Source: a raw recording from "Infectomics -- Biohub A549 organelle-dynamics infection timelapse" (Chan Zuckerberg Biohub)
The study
Live A549 human lung adenocarcinoma cells carrying fluorescent reporters were filmed on a combined label-free and light-sheet microscope, either uninfected (6 fields) or given dengue virus at MOI 5 (30 fields in five wells), to record organelles and cell state over time.

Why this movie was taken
It is one field of the dengue set, not chosen for what it shows. Left panel: green is SEC61B (endoplasmic reticulum), magenta is pAL40 (viral infection reporter). From general knowledge, not the record, sensors of this kind are anchored in the endoplasmic reticulum and move into the nucleus once cut by the viral protease. Right panel: label-free phase of the same field, one plane. 67 frames, 30 min apart, 3 to 36 h after infection (taking the archive's hours post perturbation as the first frame); 0.227 µm per pixel. Fluorescence is a projection that may miss part of the cell depth, shown with gamma 0.7 and fixed contrast; bright parts can saturate. Bleaching, drift and focus are uncorrected. Row C wells look unlike row D whatever their label, so an unrecorded treatment is possible. Fields of one well can overlap.

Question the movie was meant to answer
Do the endoplasmic reticulum, the reporter's location and cell shape or number change over this period, and if so when and in which cells?

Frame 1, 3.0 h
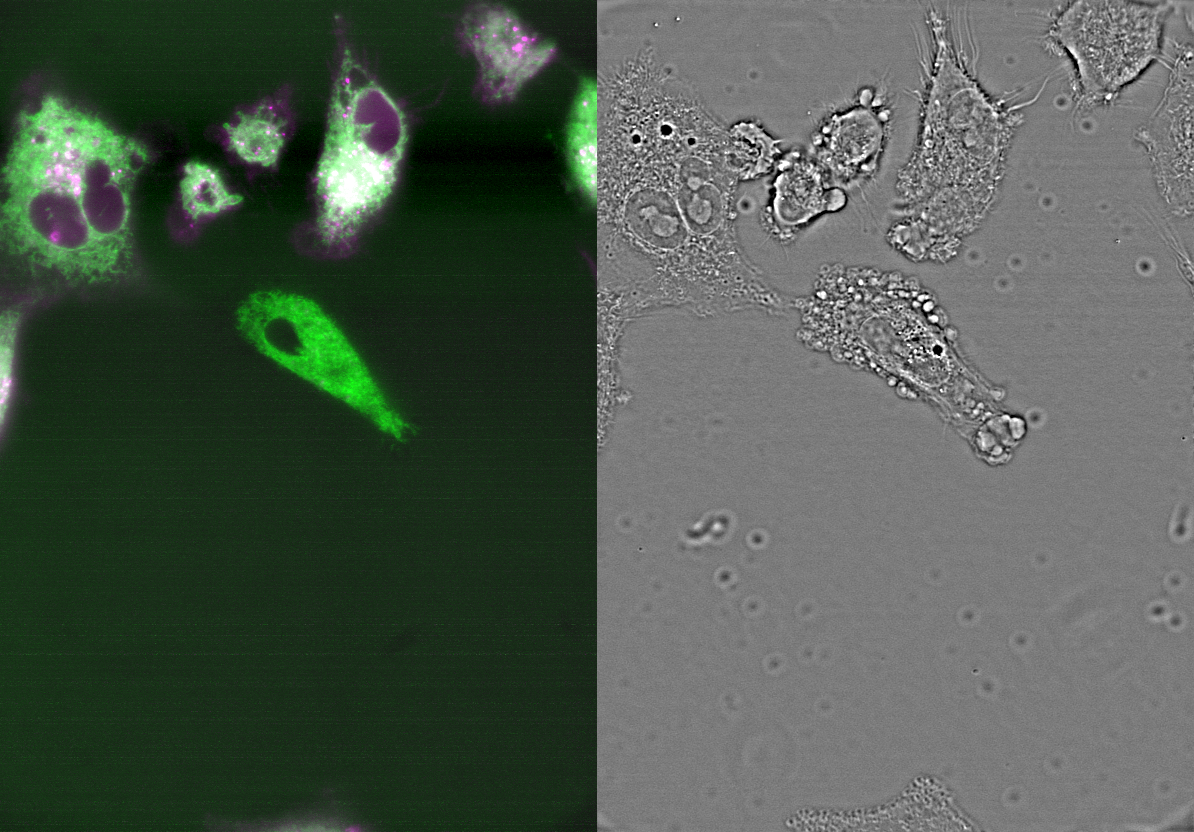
These A549 cells are sparse, migratory epithelial tumour cells whose endoplasmic reticulum (ER), marked by the translocon subunit SEC61B, is about to be tested as dengue's workplace. In other work, dengue RNA is translated at the ER into one polyprotein, which the viral NS2B-NS3 protease helps cut, while viral proteins remodel ER membranes into replication compartments. If pAL40 works like a related sensor, cleavage should free it from the ER to enter the nucleus, beginning about 8 h after infection [PMC9640912].

At 3 h the ER still looks organised. In the large cell, probably binucleate with one nucleus pinched into a smaller round lobe, it forms a dense perinuclear mass that opens into a peripheral network, and phase shows prominent nucleoli. pAL40 overlaps the ER and gathers in bright puncta beside the nuclei, perhaps in Golgi or lysosomes. It also fills the nuclei weakly here and in the elongated cell above. Uninfected cells of the same experiment show similar weak nuclear signal, so this is probably baseline, and later nuclear gain must be judged against it. The isolated spindle-shaped cell has strong SEC61B but almost no detectable pAL40, so it can report ER and shape but probably not infection. Its margin already carries many small blebs, with larger ones at its narrow end. Two small, compact cells also bear surface blebs, suggesting stress, poor attachment or recent division rather than clear viral damage.

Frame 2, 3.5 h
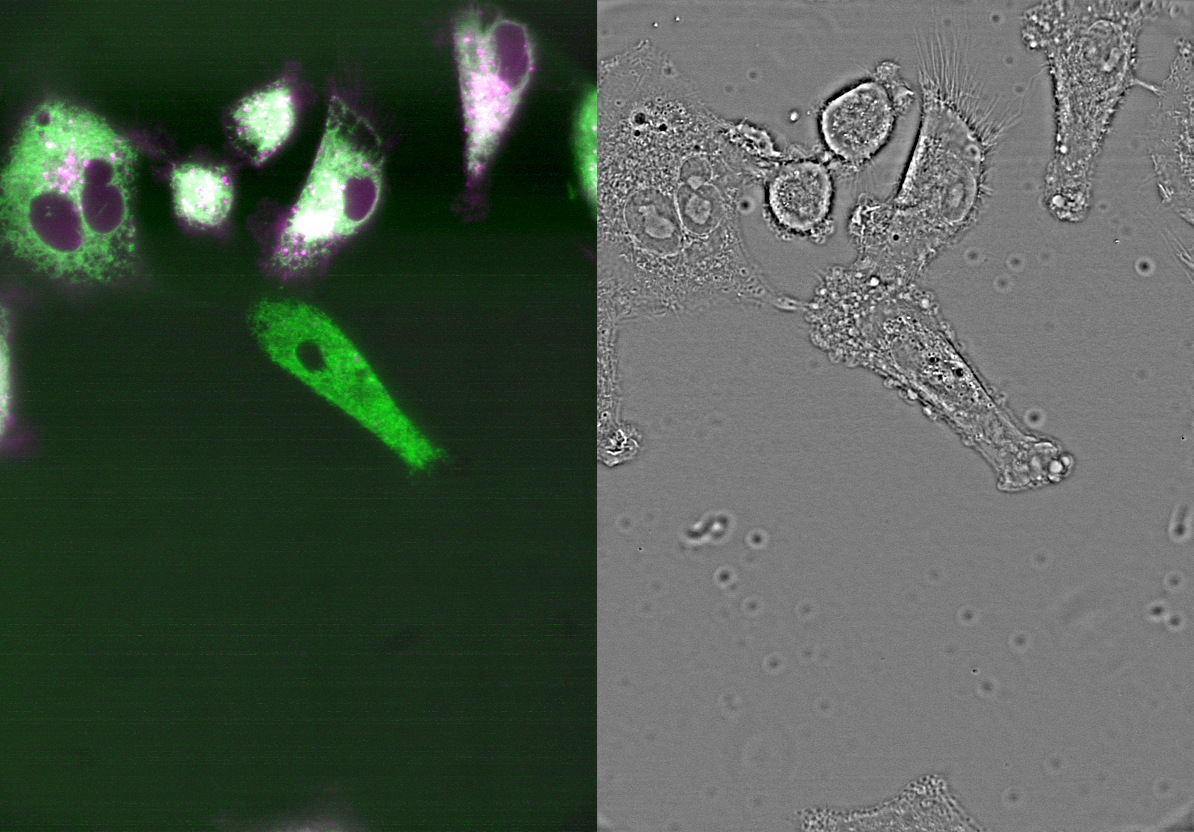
The cells are remodelling their cortex and moving, with no sign yet of a viral response. The two small cells have withdrawn most of their blebs and now have smooth, rounded outlines. Their SEC61B and pAL40 look brighter, probably because the cell bodies became thicker or entered the imaged depth rather than made more protein in 30 min. Such rapid recovery argues against death. A pair of daughters settling after division fits, though no division was seen.

The elongated cell has pulled in its upper process, leaving a fan of fine fibres, probably retraction fibres still stuck to the substrate, and a sparse ER network in the thin margin behind them. The upper-right cell has stretched into a polarised shape with a tapered tail. The spindle-shaped cell's nucleus and ER shift together toward its narrow end, which widens, consistent with migration. Nuclear pAL40 in the binucleate and elongated cells stays weak, near its first-frame level, supporting a baseline rather than protease cleavage.

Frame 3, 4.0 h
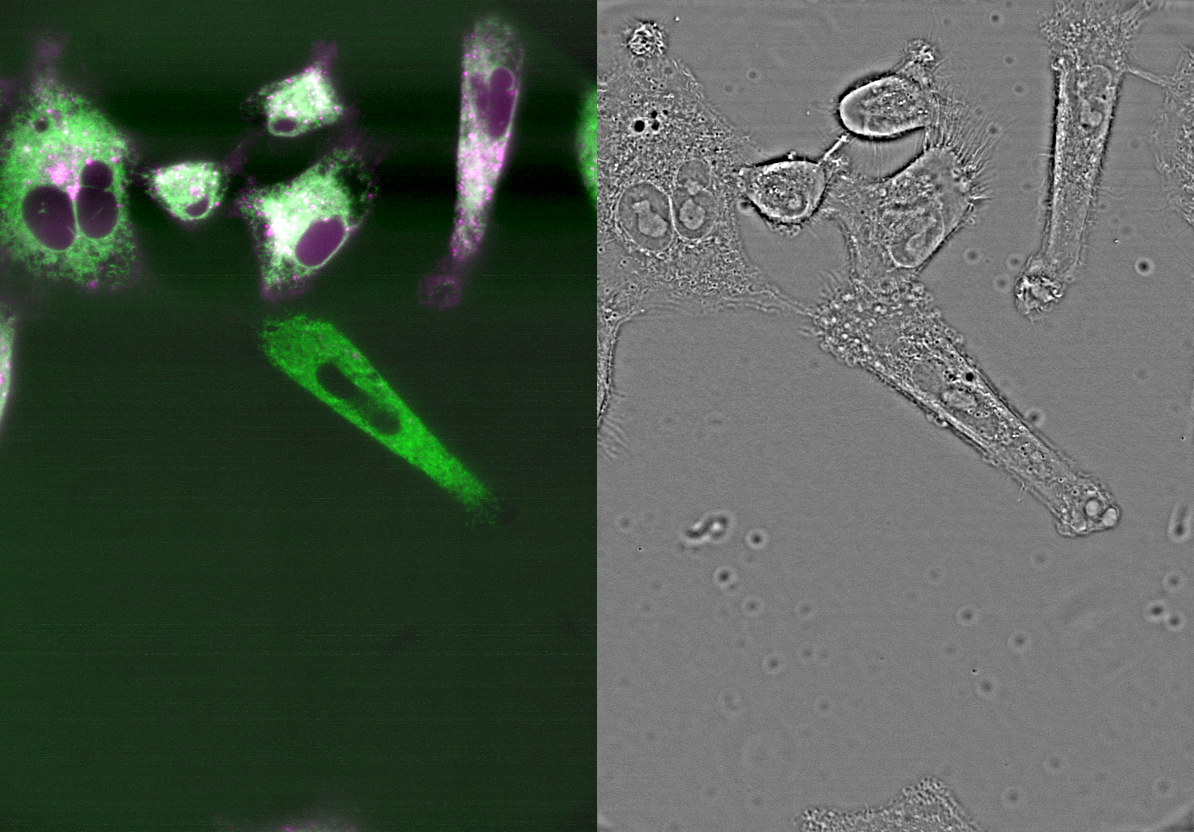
The two small cells are reattaching and spreading: they have gone from round to teardrop-shaped, their ER has thinned enough to reveal one pAL40-dim nucleus in each, and a thin strand spans the gap between them. That strand may be a post-mitotic intercellular bridge, strengthening the daughter-pair idea, although a membrane tether would look similar.

Their neighbours are still migrating. The elongated cell broadens and its marginal ER opens into a lacy network. The spindle-shaped cell lengthens as its narrow end advances; a longer ER-free nuclear area is exposed, probably because the cell flattens or its nucleus turns or stretches. In the upper-right cell, the tapered end I called a tail advances with the nucleus following, so it is more likely the front.

That front, like the binucleate cell's new upper process, contains pAL40 but little SEC61B, suggesting some reporter lies outside the ER. Such a pool could explain the weak nuclear baseline, which shows no convincing rise.

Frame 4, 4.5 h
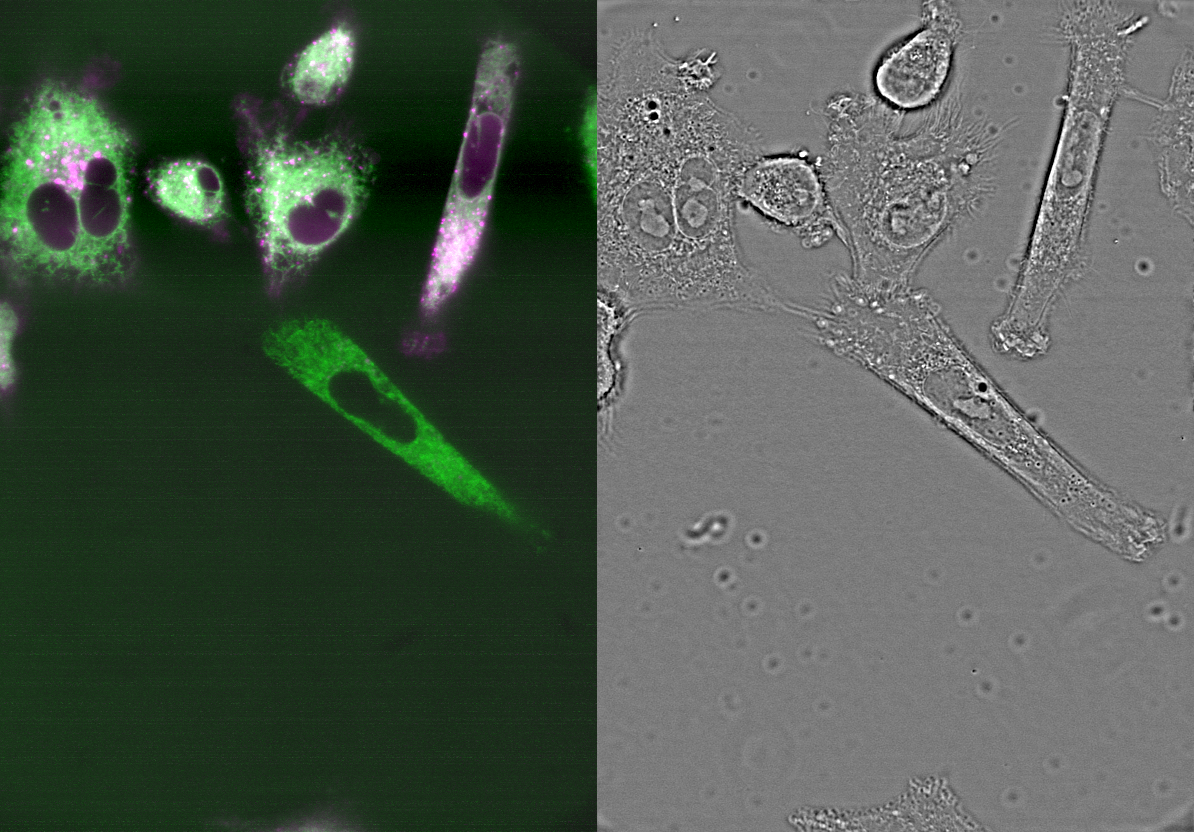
The two small cells have come apart, and their larger neighbour is spreading into the gap. The strand that joined them is no longer visible, so it has probably been severed or withdrawn; abscission would fit a daughter pair, but a snapped tether fits equally well. The upper one has moved away and become compact and ovoid again, with its nucleus obscured by bright ER, so its spreading was not sustained.

The elongated cell pushes a pAL40-containing, SEC61B-poor process between them while its dense ER opens into a lacy peripheral network. Its nucleus is now indented, with a SEC61B-positive streak that is probably a nuclear-envelope fold caused by shape change. The spindle-shaped cell extends its front while its rear barely moves, so it is stretching. In the upper-right cell, nucleus and front advance together.

Nuclear pAL40 does not rise in any cell and looks slightly dimmer in the elongated one, so these ER changes are best explained by motility, not infection.

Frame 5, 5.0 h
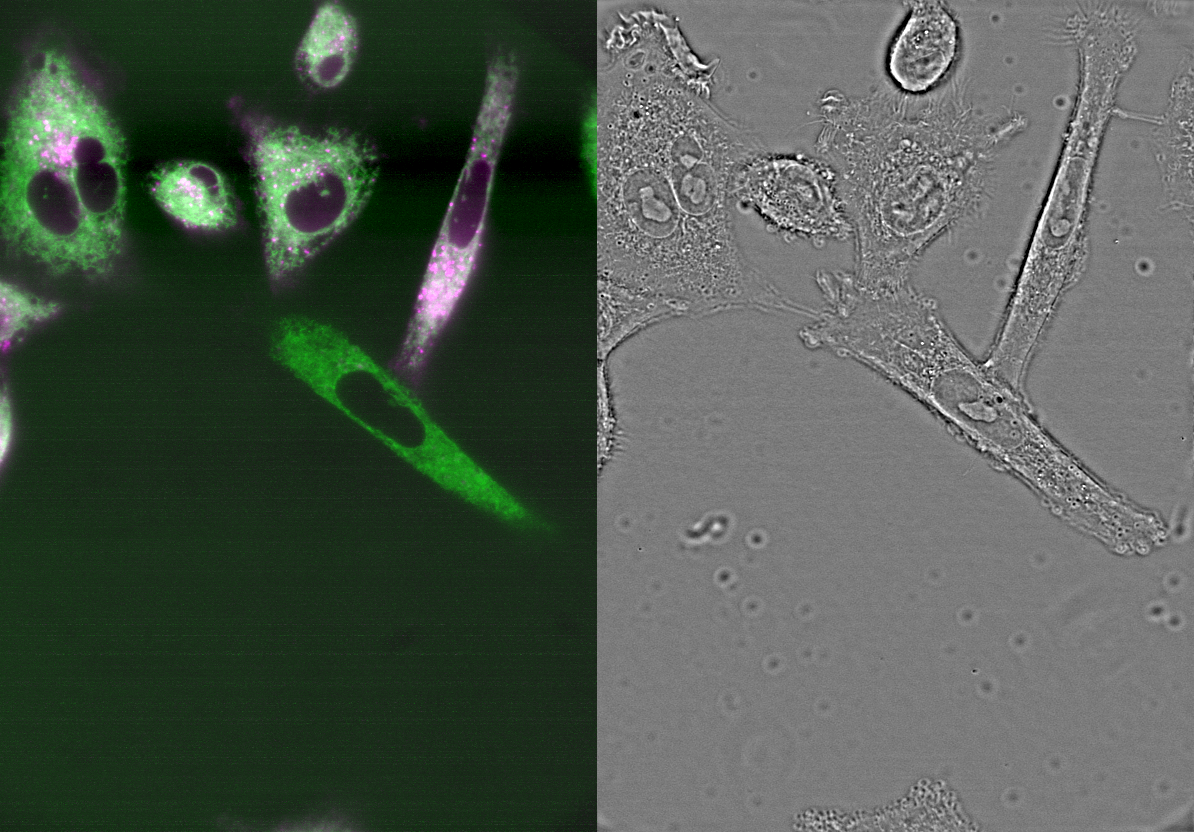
The upper-right cell has migrated into its neighbour: its front now touches the flank of the spindle-shaped cell, and its nucleus has been carried a long way toward that front while a thin rear stays anchored. The nucleus has narrowed within this slim body. The broad pAL40-containing, SEC61B-poor front has tapered at contact, perhaps contact inhibition of protrusion. The spindle-shaped cell's tip has nearly stopped advancing, though its ER edge still moves about 5 µm into that end; contact cannot be assumed to be the cause of the slowing.

The elongated cell's ER has become more triangular and its nuclear indentation has opened, leaving a small SEC61B-positive spot, probably a remnant of the envelope fold. Such quick relaxation favours mechanical deformation over viral damage.

The binucleate cell ruffles at its upper edge as its ER extends there, while a new pAL40-positive cell pushes in below it. Of the small cells, the upper remains compact but reveals its nucleus again. Nuclear pAL40 still does not rise in any cell, so there is no reporter evidence of viral protease activity yet.

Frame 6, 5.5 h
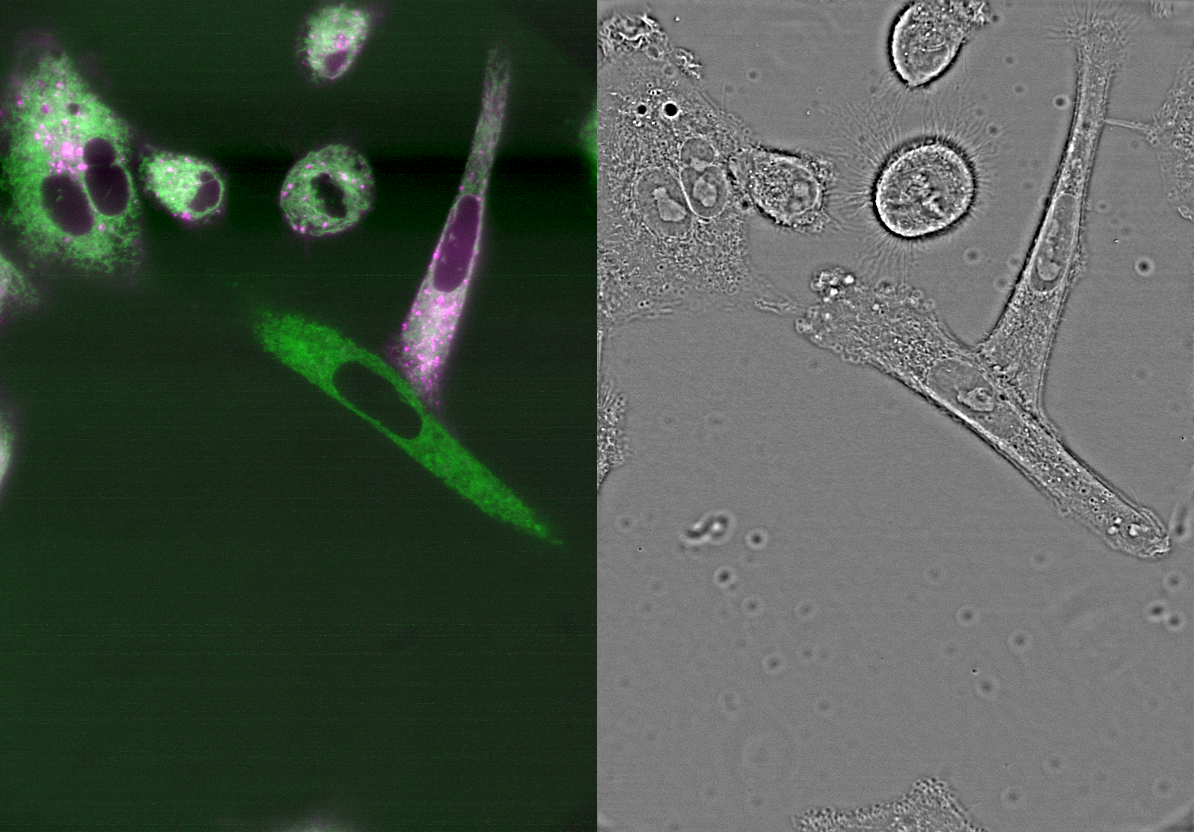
The elongated cell has most likely entered mitosis. It has pulled its triangular body into a smooth sphere, leaving radial retraction fibres that mark its former footprint. Its oval nucleus is replaced by an irregular ER-free core without a clear SEC61B rim, which suggests the nuclear envelope has broken down. A faint oblique bar in phase could be aligning chromosomes, so prometaphase or metaphase is plausible. The ER now forms concentric, curved sheets around the core, while pAL40 puncta scatter peripherally. The absence of blebs and the ordered ER argue against death. For now, reporter location in this cell cannot report infection.

The binucleate cell carries two round vacuoles, the larger about 3 µm across and excluding ER, near the edge that was ruffling. Similar bodies have been there in changing number since 3.0 h, so a steady turnover of macropinosomes is a good guess. Its juxtanuclear pAL40 cluster also loosens.

The upper-right cell's front re-widens along its neighbour, so contact did not lastingly stop protrusion. Its nucleus looks wider and slightly richer in pAL40, but this needs to persist before it counts as cleavage.

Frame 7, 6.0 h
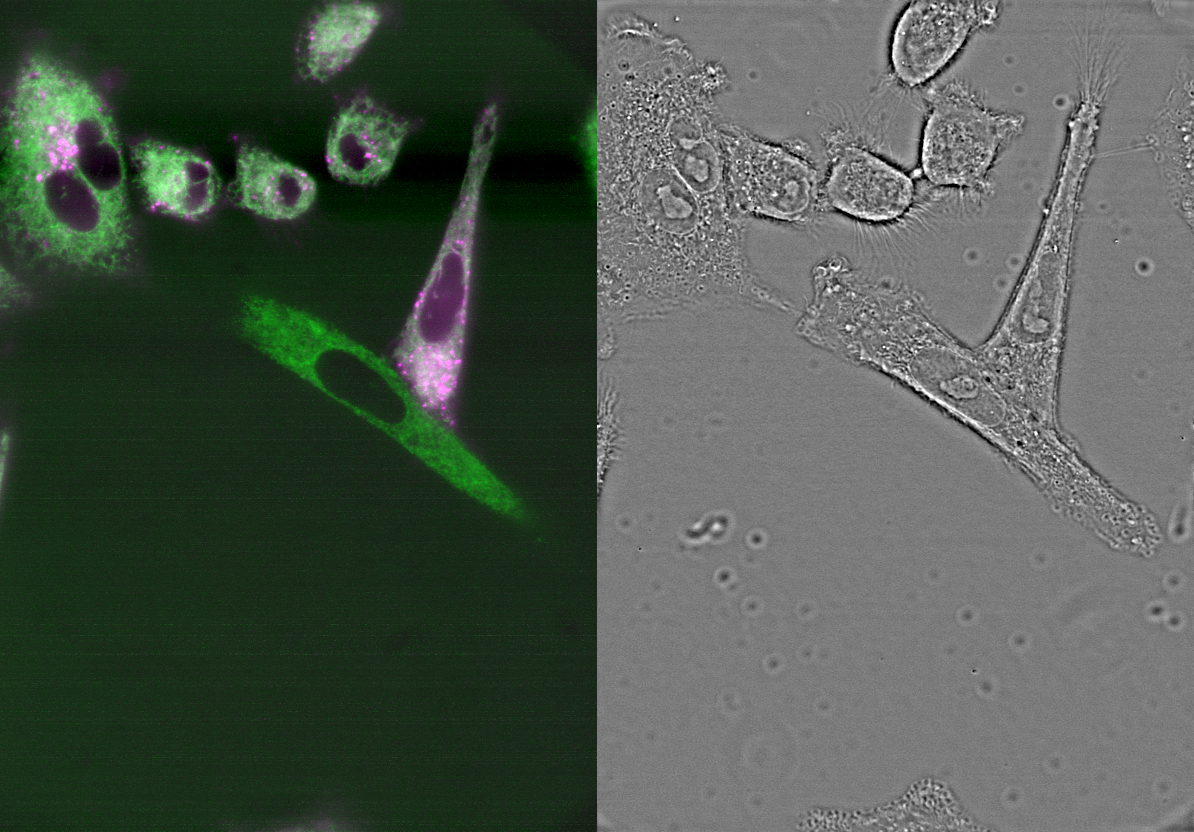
The elongated cell has completed mitosis, confirming the earlier reading. Within 30 min its sphere has become two daughters, each already spreading with ragged ER-bearing margins over old retraction fibres. Each holds a compact ER-free nucleus, so the envelope has probably reformed. A small refractile spot where they meet is probably the midbody, meaning abscission may still be pending. Their nuclei stay pAL40-dim. A pre-existing pool of cleaved, import-competent reporter should have re-entered them, so this weakly argues against substantial cleavage, though import may not have finished.

The upper-right cell has detached its rear, which recoils and leaves a fan of retraction fibres. Its pAL40 puncta crowd ahead of the nucleus, which now shows an envelope fold. Nuclear pAL40 persists but does not clearly climb, so shape or thickness remains the simpler explanation.

The binucleate cell has no large vacuole at this moment and its pAL40 cluster has regathered, fitting macropinosomes that come and go. The small cell beside it has a SEC61B line across its nucleus, probably a fold or lobing.

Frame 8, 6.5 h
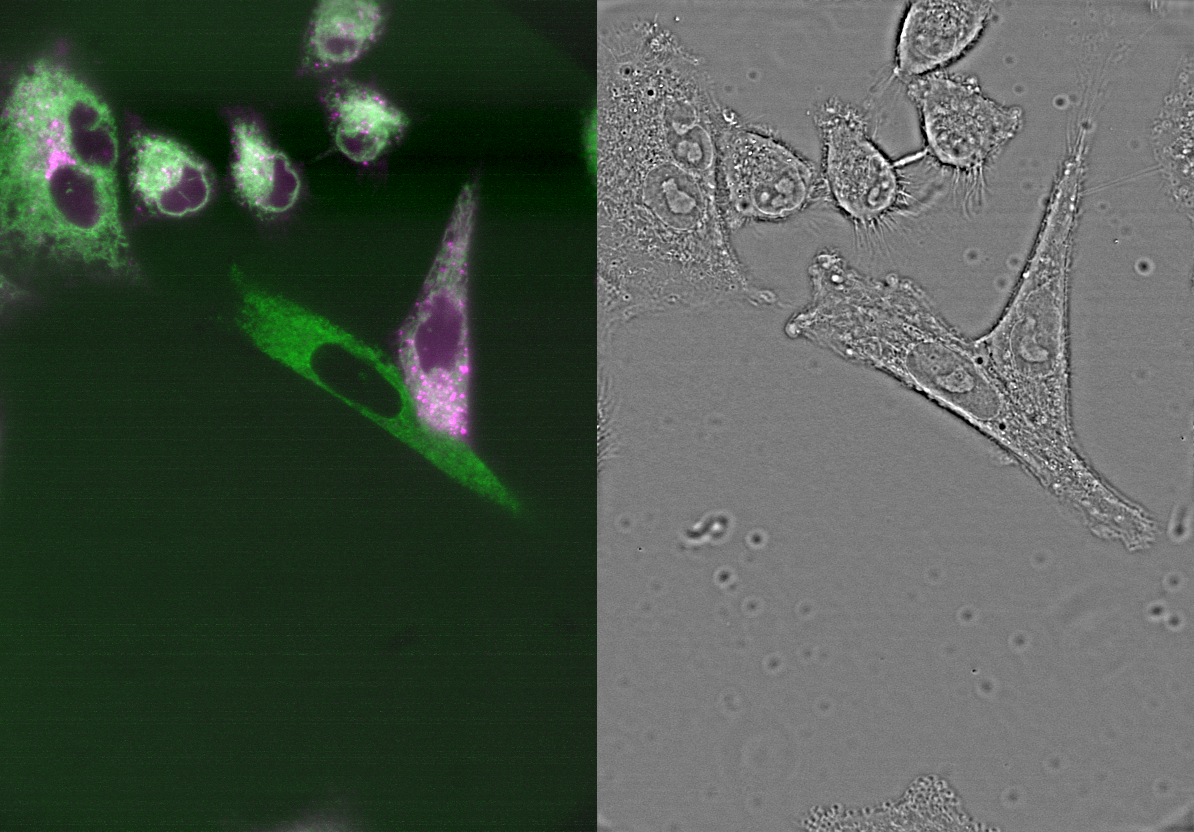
The daughters are moving apart while still joined, so cytokinesis has not finished. The refractile spot of 6.0 h has become a short, straight bridge with a faint SEC61B strand reaching into it, which supports the midbody reading. The left daughter extends away from its sister, and tension from such crawling probably stretches the bridge.

Their nuclei are now bounded by clear SEC61B rims. The left one is larger and lobed, and pushed toward the bridge with the dense ER on the opposite side, consistent with early-G1 nuclear expansion. The small cell beside the binucleate cell has a similarly large, folded nucleus, so recent division remains plausible there. The daughters' nuclei hold only weak pAL40, so with clear envelopes there is still no convincing sign of cleaved reporter accumulating.

The upper-right cell keeps drawing in its rear ER as its nucleus shortens and widens, probably released from stretch. Its pAL40 puncta stand out more sharply, perhaps as vesicles, but nuclear signal stays near its earlier level.

